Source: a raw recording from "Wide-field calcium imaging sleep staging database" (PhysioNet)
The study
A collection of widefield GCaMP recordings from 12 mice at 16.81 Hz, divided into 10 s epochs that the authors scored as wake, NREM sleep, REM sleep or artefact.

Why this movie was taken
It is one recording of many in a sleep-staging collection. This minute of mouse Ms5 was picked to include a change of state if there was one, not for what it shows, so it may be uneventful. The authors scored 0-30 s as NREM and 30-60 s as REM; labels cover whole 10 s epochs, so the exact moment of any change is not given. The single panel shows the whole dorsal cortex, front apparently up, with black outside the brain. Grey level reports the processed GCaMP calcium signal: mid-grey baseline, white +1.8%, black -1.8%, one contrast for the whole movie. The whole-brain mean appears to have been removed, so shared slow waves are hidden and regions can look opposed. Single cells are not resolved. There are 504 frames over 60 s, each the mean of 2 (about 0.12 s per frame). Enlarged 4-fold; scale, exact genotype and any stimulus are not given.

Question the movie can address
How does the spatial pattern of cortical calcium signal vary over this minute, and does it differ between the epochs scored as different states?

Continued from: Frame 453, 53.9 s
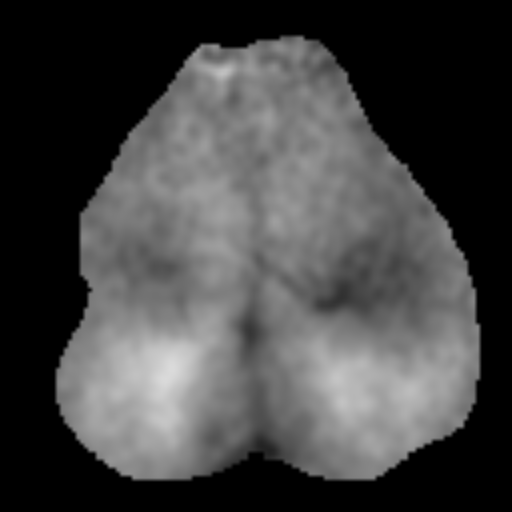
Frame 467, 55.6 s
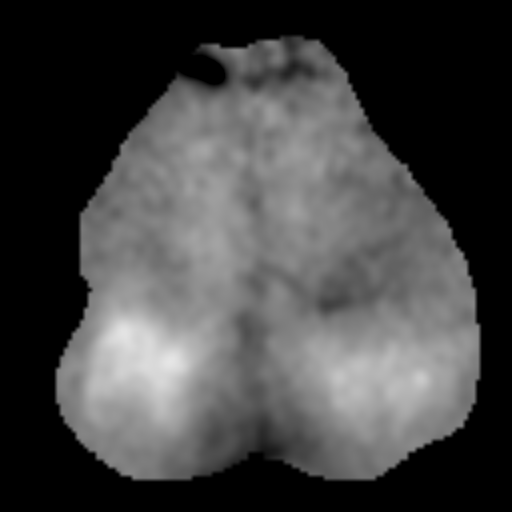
Visual cortex renews its one-sided advantage while somatosensory cortex emerges from its low on both sides. The leading visual area brightens from about 54.8 s and spreads forward and laterally into an arc, probably including higher visual areas; its partner stays broadly active and gains a little laterally. Local recurrent or thalamic drive probably adds firing on that side. The shallower somatosensory low has nearly gone by 55.3 s, while the deeper one contracts toward the parietal branch, as expected if tissue firing recovers over residual blood absorption. Posteromedial cortex, probably including retrosplenial areas, darkens on both sides, so a falling subtracted mean cannot explain everything.

One frontal pole brightens, then drops to the display floor between 55.0 and 55.3 s, and the midline sinus flashes brighter in between. Such a sharp, near-instant reversal is unlikely to be GCaMP decay; movement or a changing edge shadow fits better, and a REM twitch is one possible cause. The leading visual area and both somatosensory areas jump by up to 0.2% in the same tenth of a second. Their rise began earlier, so it is not wholly an artefact, but that last step may be partly movement.

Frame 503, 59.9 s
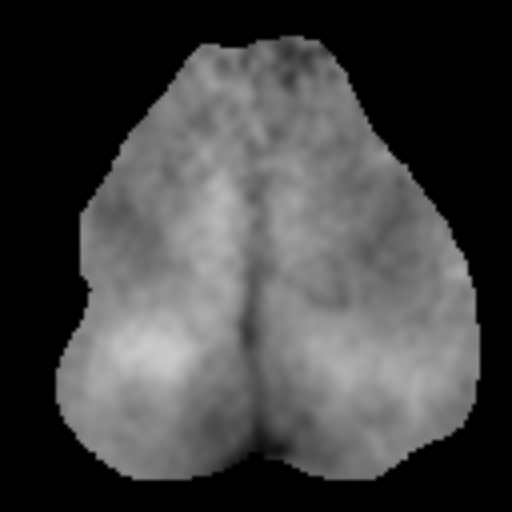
The cortex ends the minute with visual activity fading and a weak medial-lateral split, still within REM-scored sleep. The leading visual area peaks near 56.5 s, then contracts from an arc to a dimmer core, and its partner fades to a broad, weak band; local drive on the leading side is probably waning. Active visual cortex now lies well forward and lateral, while the posterior core that dominated earlier is at or below average. Somatosensory recovery differs by side. The shallower side briefly rises just above average around 56-57 s, then slips back as a diffuse low forms toward lateral frontal cortex. The deeper side keeps recovering until about 58.5 s, to only -0.2%, and then sags slightly. A strip beside the midline, probably medial motor and parietal cortex, strengthens by 59.2-59.9 s, more on one side, probably through shared thalamic or callosal input.

The dark parietal branch fades with the deeper low, so the two remain linked. Posteromedial cortex stays dark while visual cortex is active, weakening my suggested retrosplenial-visual coupling, although sinus blood may contribute. The frontal-pole deficit disappears by about 56.3 s, supporting an artefact.

Similar splits occurred in NREM, so this minute shows no clear REM-specific pattern.

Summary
Recurrent circuits, thalamic loops and callosal axons tie cortical areas together, and GCaMP reports their pooled calcium relative to the brain-wide mean. In NREM-scored sleep, frontal-motor and lateral somatosensory cortex began above average in both hemispheres (0.0 s). Visual cortex overtook motor cortex by 3.3 s, while somatosensory cortex fell into paired lows (7.6 s). Motor cortex strengthened again at 11.2-14 s as visual activity dipped, but visual dominance then grew and peaked near 23 s at the display limit. This posterior pattern crossed the 30 s scoring boundary without an abrupt change. In REM-scored sleep, the somatosensory low deepened to the display floor in one hemisphere (39.0-40.8 s), then the map levelled by 46.3 s. Visual activity rebuilt with the other hemisphere leading (51-56 s) and with its active zone farther forward, and the minute ended with a weak, patchy pattern (59.9 s). Shared thalamic, callosal and neuromodulatory input probably set these seconds-long shifts, with local circuits adding asymmetry; residual blood absorption probably shaped parts of the lows.

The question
Partly. The movie clearly shows that the balance between areas changes over seconds, from frontal-lateral (0.0 s) to posterior dominance (7.6, 23.9 and 40.8 s) and then near-levelling (59.9 s). It does not show a clear difference between states. The average maps of the two halves are alike (correlation 0.85), and the map changes less across the boundary (15-30 s against 30-45 s, root-mean-square 0.18%) than within NREM (0.37%) or within REM (0.46%). Faster regional fluctuations (0.3-0.8 Hz) shrink by about 40%, but mostly before REM scoring starts. The strongest motor activity appears only in NREM, and the deepest somatosensory low only in REM, but neither can be called a state marker. Another NREM-to-REM minute from the same mouse (Ms5_fc10) lacks this pattern: visual cortex is below average and declines in REM while somatosensory cortex rises. Labels are coarse, and mean subtraction hides shared slow waves, the expected NREM signature.

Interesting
1. Posterior dominance is strong from about 16 s and peaks near 23 s, before REM scoring starts. In other mice an occipital pattern becomes more frequent in the 20 s before REM and dominates it (PMC9653484), so visual networks may enter a REM-like state early; but its absence in Ms5_fc10 and its decline during REM here leave ordinary NREM variation possible. Confidence is high in the timing and low in the link to REM. Align many NREM-REM and NREM-wake transitions to continuous EEG/EMG, using data that keep the global mean.

2. Somatosensory lows recur in both hemispheres, usually deeper on the side with the prominent parietal vessel branch, and another REM recording of this mouse (Ms5_fc6) shows the same asymmetry. The branch is dark in this minute but turns brighter than its surroundings in other recordings of this mouse, so it carries blood or movement signal. Blood volume climbs over tens of seconds in REM (PMC7758068). Paired neuronal quieting with one-sided absorption could explain the lows. Confidence is high in the recurrence and moderate in the mixed origin. Compare the raw fluorescence and reflectance channels, image a calcium-insensitive fluorophore, or record spikes on both sides.

3. Posterior cortex splits late in REM. From about 46 s the active zone moves forward and, late in the minute, laterally, and by 55-60 s the posterior visual core and posteromedial cortex are at or below average. Higher visual or posterior parietal areas may uncouple from primary visual or retrosplenial cortex. Confidence is high in the pattern and low in its cause, since sinus blood may contribute near the midline. Map visual areas by retinotopy and test other REM bouts with eye tracking.

